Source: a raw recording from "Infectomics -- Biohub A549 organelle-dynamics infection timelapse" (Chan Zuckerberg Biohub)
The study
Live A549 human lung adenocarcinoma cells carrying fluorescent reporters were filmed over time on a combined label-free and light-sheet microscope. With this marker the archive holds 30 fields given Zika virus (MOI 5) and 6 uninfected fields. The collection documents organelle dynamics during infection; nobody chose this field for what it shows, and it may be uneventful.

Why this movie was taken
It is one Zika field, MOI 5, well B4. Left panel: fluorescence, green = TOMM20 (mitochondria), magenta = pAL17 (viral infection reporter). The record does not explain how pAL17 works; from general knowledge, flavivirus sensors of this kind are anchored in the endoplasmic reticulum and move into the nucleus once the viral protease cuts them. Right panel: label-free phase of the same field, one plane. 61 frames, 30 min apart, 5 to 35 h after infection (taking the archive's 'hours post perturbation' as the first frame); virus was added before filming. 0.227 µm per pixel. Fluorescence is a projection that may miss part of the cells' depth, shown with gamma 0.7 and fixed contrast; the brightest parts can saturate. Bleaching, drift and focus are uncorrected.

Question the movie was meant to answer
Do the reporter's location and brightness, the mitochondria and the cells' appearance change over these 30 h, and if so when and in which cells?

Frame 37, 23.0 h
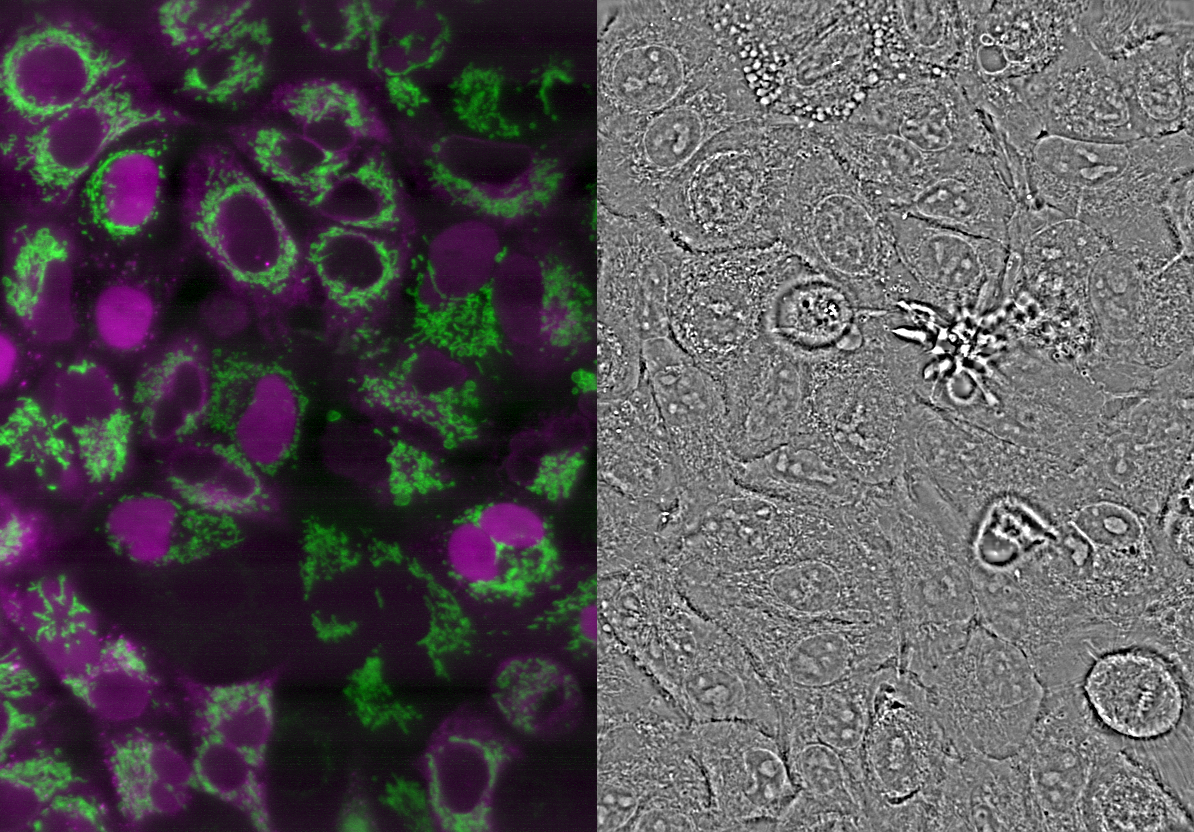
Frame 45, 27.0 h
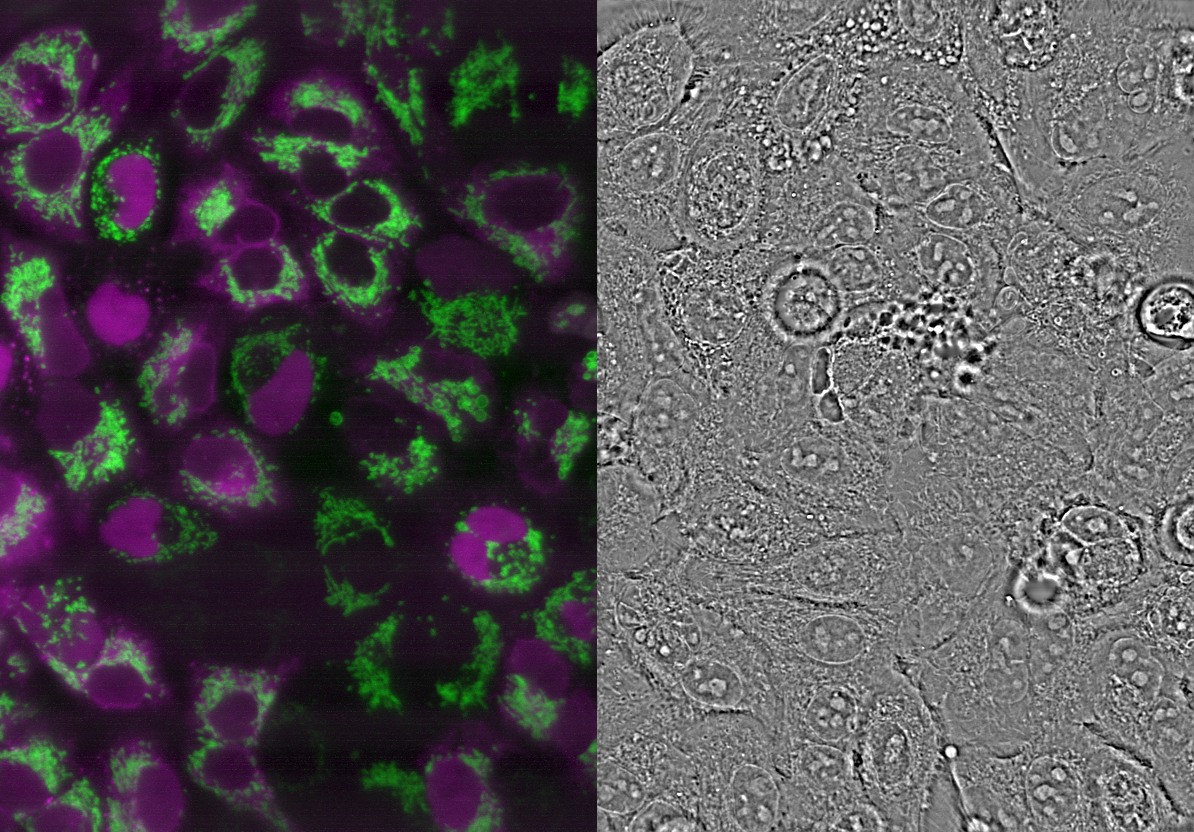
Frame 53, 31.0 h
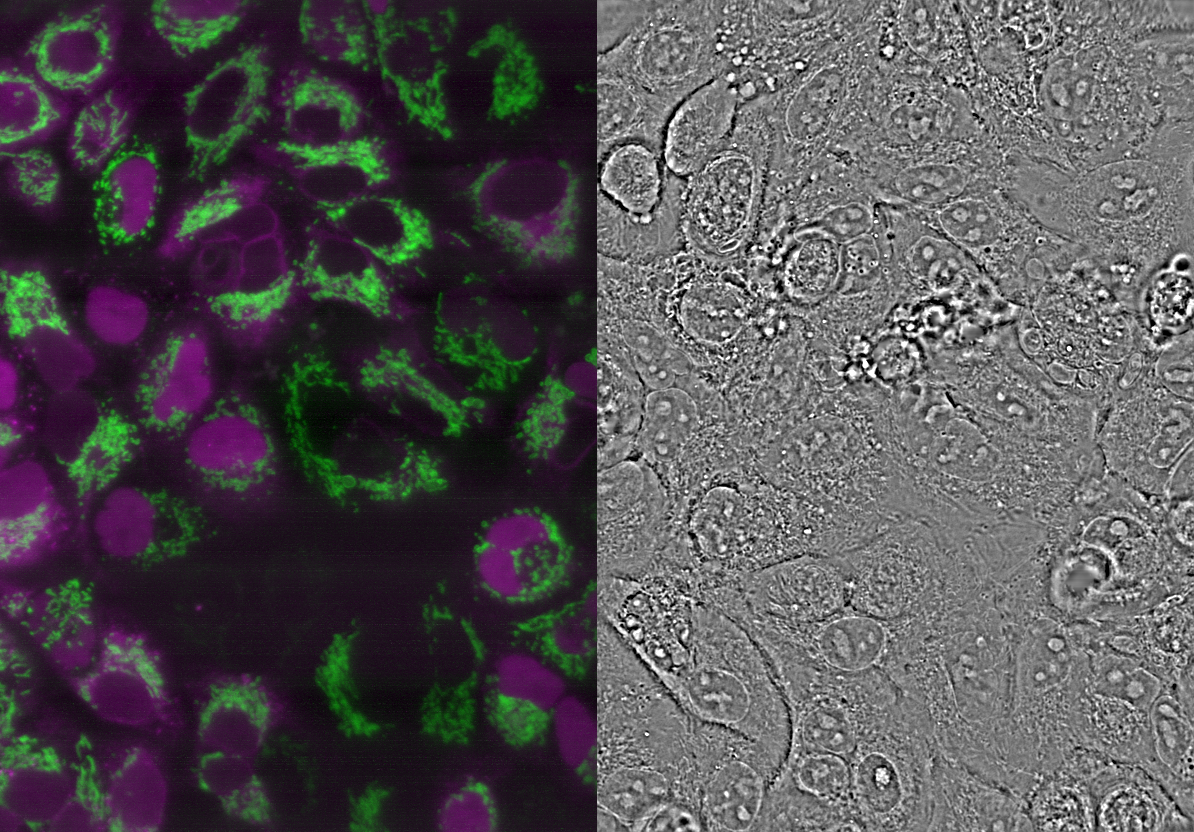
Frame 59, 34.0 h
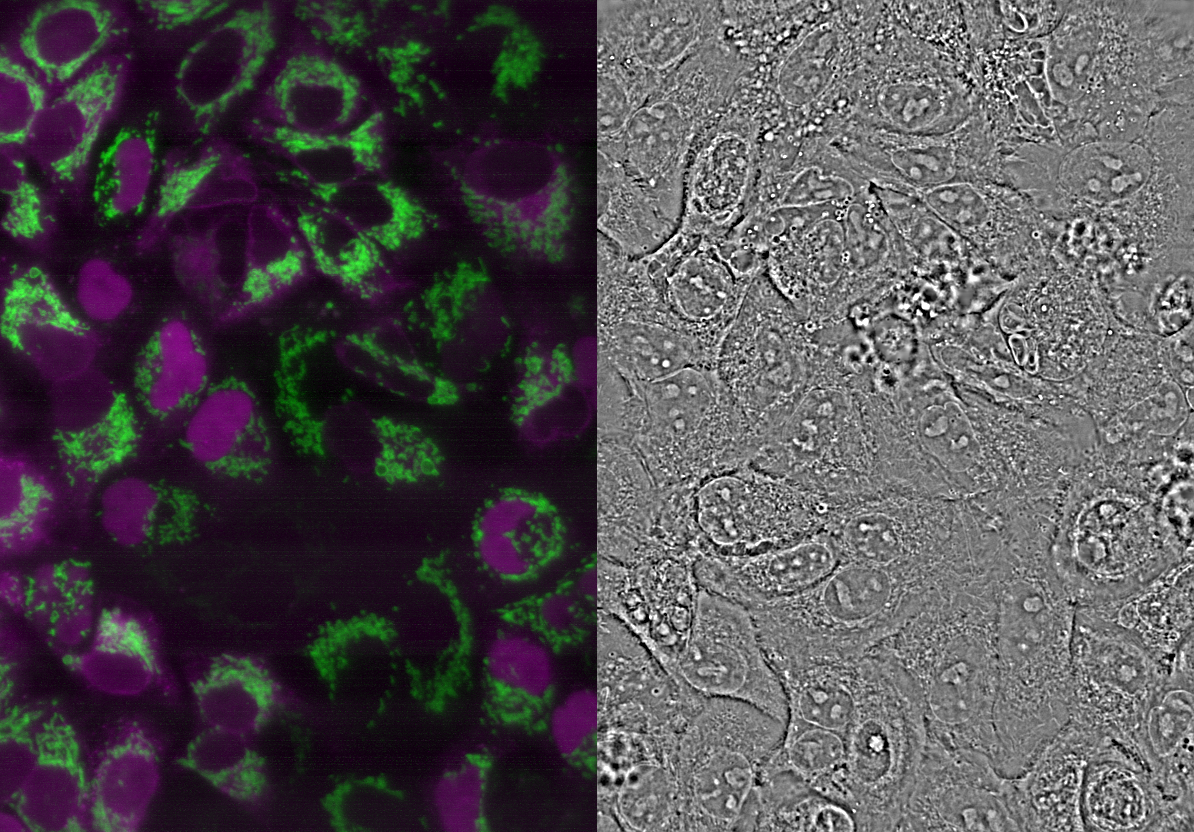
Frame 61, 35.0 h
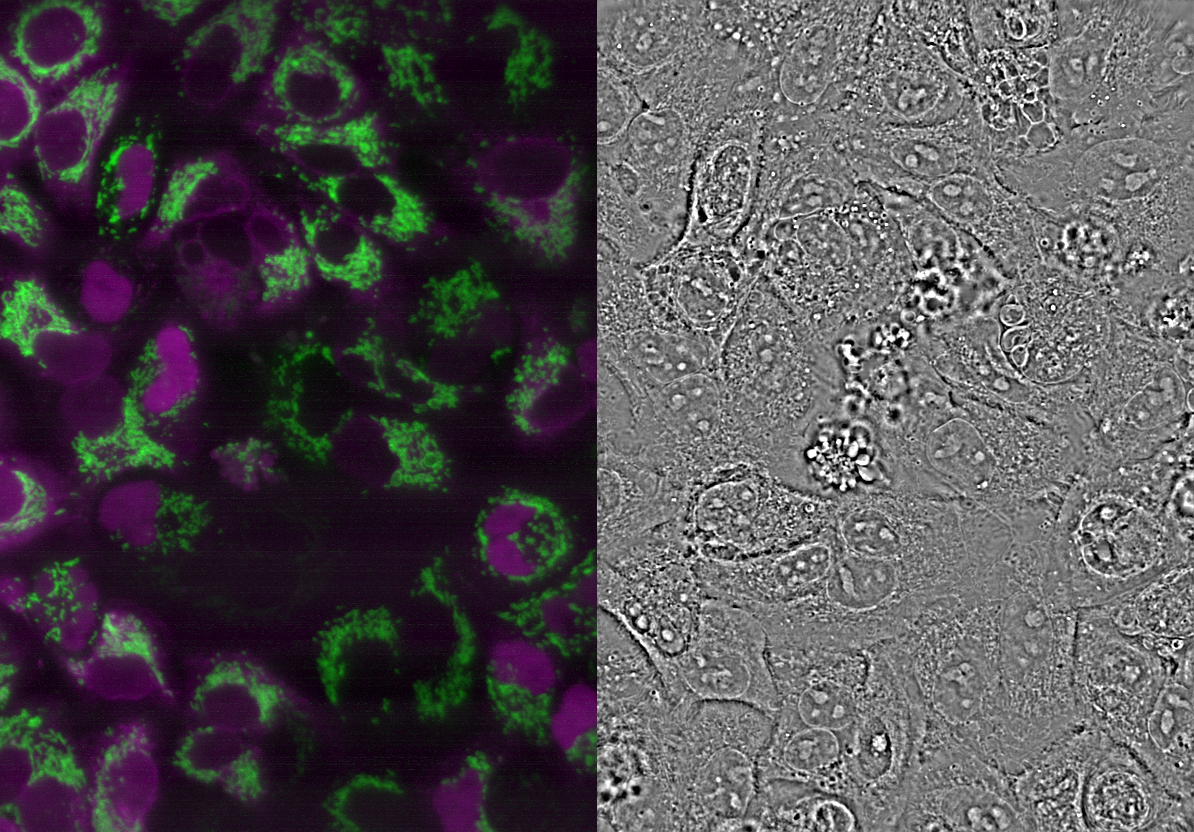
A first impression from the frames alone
Possible cell-in-cell event: the rounded cell becomes ringed by a neighbour's pAL17 membrane, then a granular patch with round vacuoles appears. Seen: from 30.5 h a pAL17 ring with a smaller round profile inside lies against the daughters' nuclear rims. The ring loses definition by about 32.5 h, a broader granular area replaces it, and at 35 h pAL17 outlines dark round bodies beside an uneven reporter patch. Established: epithelial cells can engulf living or dying neighbours, whose vacuoles are then digested. Inference: engulfment and breakdown would fit this order. Re-spreading of the rounded cell over its neighbours fits too. If a host with uncut sensor ate a stressed infected cell, that would be a route for virus or immune signals to pass between cells.

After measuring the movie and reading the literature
Long-rounded cell re-spreads; it is not eaten
One cell that balled up, apparently to divide, stayed round for about 13 to 14 hours and was not seen to be eaten by its neighbours: it flattened out again beside them, probably with several unequal nuclei after a division that failed, although no DNA label proves this.

This is one cell in one of five movies. The decisive tests, z-sections and a DNA label, could not be run. One test I could run counts against part of my reading: the dark bodies in the final cell hold less reporter than any of 13 nuclei sampled nearby (ratios 0.08 and 0.12 against 0.15-0.74), and less than the same cell's earlier nucleus (0.40-0.67). They could be fluid vacuoles.

The first reader saw a round body ringed by reporter, then a granular patch with vacuoles, and proposed that a cell had been eaten. The shapes are real. Following the cell in time gives another story.

At 17.0 h it is flat, with one nucleus and unusually faint mitochondria. Half an hour later it is round, the nuclear rim has gone and a dark centre appears. This looks like entry into mitosis, an inference. Phase in every frame shows one round body for about 13-14 h, with no division seen. A neighbour rounds and becomes two daughters within an hour. Those daughters are the supposed eaters.

Fluorescence almost loses the round cell at 24-30 h, although phase shows it, so it probably lay outside the projected depth. It returns at 30.5 h between the daughters, denting one nucleus. Neighbour-level signal surrounds 19-21 of 24 sectors at a low threshold and 13-18 at a higher one, with a gap on the left in all five frames. A projection can create such cupping by overlap, and can also hide a brief enclosure. Temporary entrapment with escape, known for entosis (PMC10907354), stays open.

The fate argues against digestion. A mitochondrial network as dim as before rounding reappears within the profile and spreads to 35 h as the cell flattens. The granular patch is therefore most likely the re-spread cell. It contains at least three rimmed bodies of unequal size and no other visible nucleus, with thin outlines and textured interiors in phase. Texture ranges overlap those of vacuoles, so this favours nuclei only weakly.

The best account, about 60%, is a failed prolonged mitosis ending without division. Drug-held A549 cells slip out after 18.6 h on average (PMC3006339). Zika disturbs mitosis in neural progenitors (PMC5180086), and strong light can delay mitosis in RPE1 cells (PMC10620154). Cause is untested here.

No same sequence was noticed in four other movies, two infected and two not, in a coarse search. The record reports nothing on it. The value is a correction: re-spreading, not cell eating.

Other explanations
1. Complete engulfment and digestion (first reader), about 3%. For: round profile, dented neighbour nucleus, pAL17 signal around 19-21 of 24 sectors at the low threshold. Against: a gap at 135-180 degrees in all five frames measured; faint TOMM20 persists and spreads; the end state is a flat cell.
2. Temporary cell-in-cell, partial or complete, followed by escape, about 15%. For: the same cupping, crescent-like neighbour nucleus at frames 53-56, and published release of 12-18% of internalised cells. Against: gap in the projection; the cell was round for hours before contact; squeezing between two cells can dent a nucleus. Not excluded without z-sections. It can coexist with slippage.
3. Non-mitotic (stress) rounding, recovery, and fluid vacuoles rather than nuclei, about 25%. For: bodies darker than 13 of 13 sampled nuclei and than the cell's own earlier nucleus. Against: abrupt loss of the nuclear rim, dark central zone, no other nucleus visible, textured bodies with thin outlines.
4. Light-induced mitotic delay is a possible cause within the best explanation; strong 488 nm light prolongs mitosis in RPE1. The one neighbour timed divided in at most 1 h under the same light.
5. Projection, averaging or splicing: projection can create apparent enclosure by overlaying cells at different heights, and probably explains the near disappearance at 24-30 h. It cannot explain rounding and re-spreading, which phase shows independently in successive frames. Whole event as artefact, about 2%.

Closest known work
NEAREST OPENED: PMC3006339 (opened, passages). A549 cells held in mitosis by a kinesin-5 inhibitor, with a caspase inhibitor, slip out after 18.6 h on average; fewer than 10% die in mitosis with the kinesin inhibitor alone. Same: cell line, many hours of rounding, survival. Differs: drug arrest, no virus. Left as new: only one probable, undrugged case in a Zika-exposed field.
PMC5180086 (opened, passages): Zika raises abnormal mitoses in human neural progenitors, with micronuclei and polyploidy. Same: virus. Differs: cell type; the passages read describe lagging and multipolar divisions, not a hold of many hours.
PMC5505699 (opened, passages): mitosis-driven entosis in adherent cancer cells, inner-cell death predominant. Differs: no death here and no proven closure.
PMC10907354 (opened, passages): entosis review; crescent host nucleus, release of 12-18% of internalised cells.
PMC10620154 (opened, passages): strong 488 nm light prolongs mitosis in RPE1.
PMC4562906, PMC9816111 (not opened, abstracts only): slippage giving multinucleate cells; entosis-like process with lengthened mitosis in Pals1 mice.

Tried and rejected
Automatic tracker for long-rounded cells: mostly granular cytoplasm and debris; it followed the main cell only in frames 26-38, so no counts were taken. Flood-fill areas leaked at frames 25 and 57-58 and at some thresholds; only frame 61 is quoted. The frame-25 cytoplasm sample in a check fell outside the cell; it was replaced by the ratio in a check. The first texture comparison used one vacuole; with 12 vacuole samples and 13 nuclei the separation is weaker. The first polar profile suggested an open left side; the 24-sector version narrowed the gap to about 3-5 sectors. TOMM20 at frames 41-50 is unusable. The cell's later pAL17 rise is not interpreted, because depth and background change.

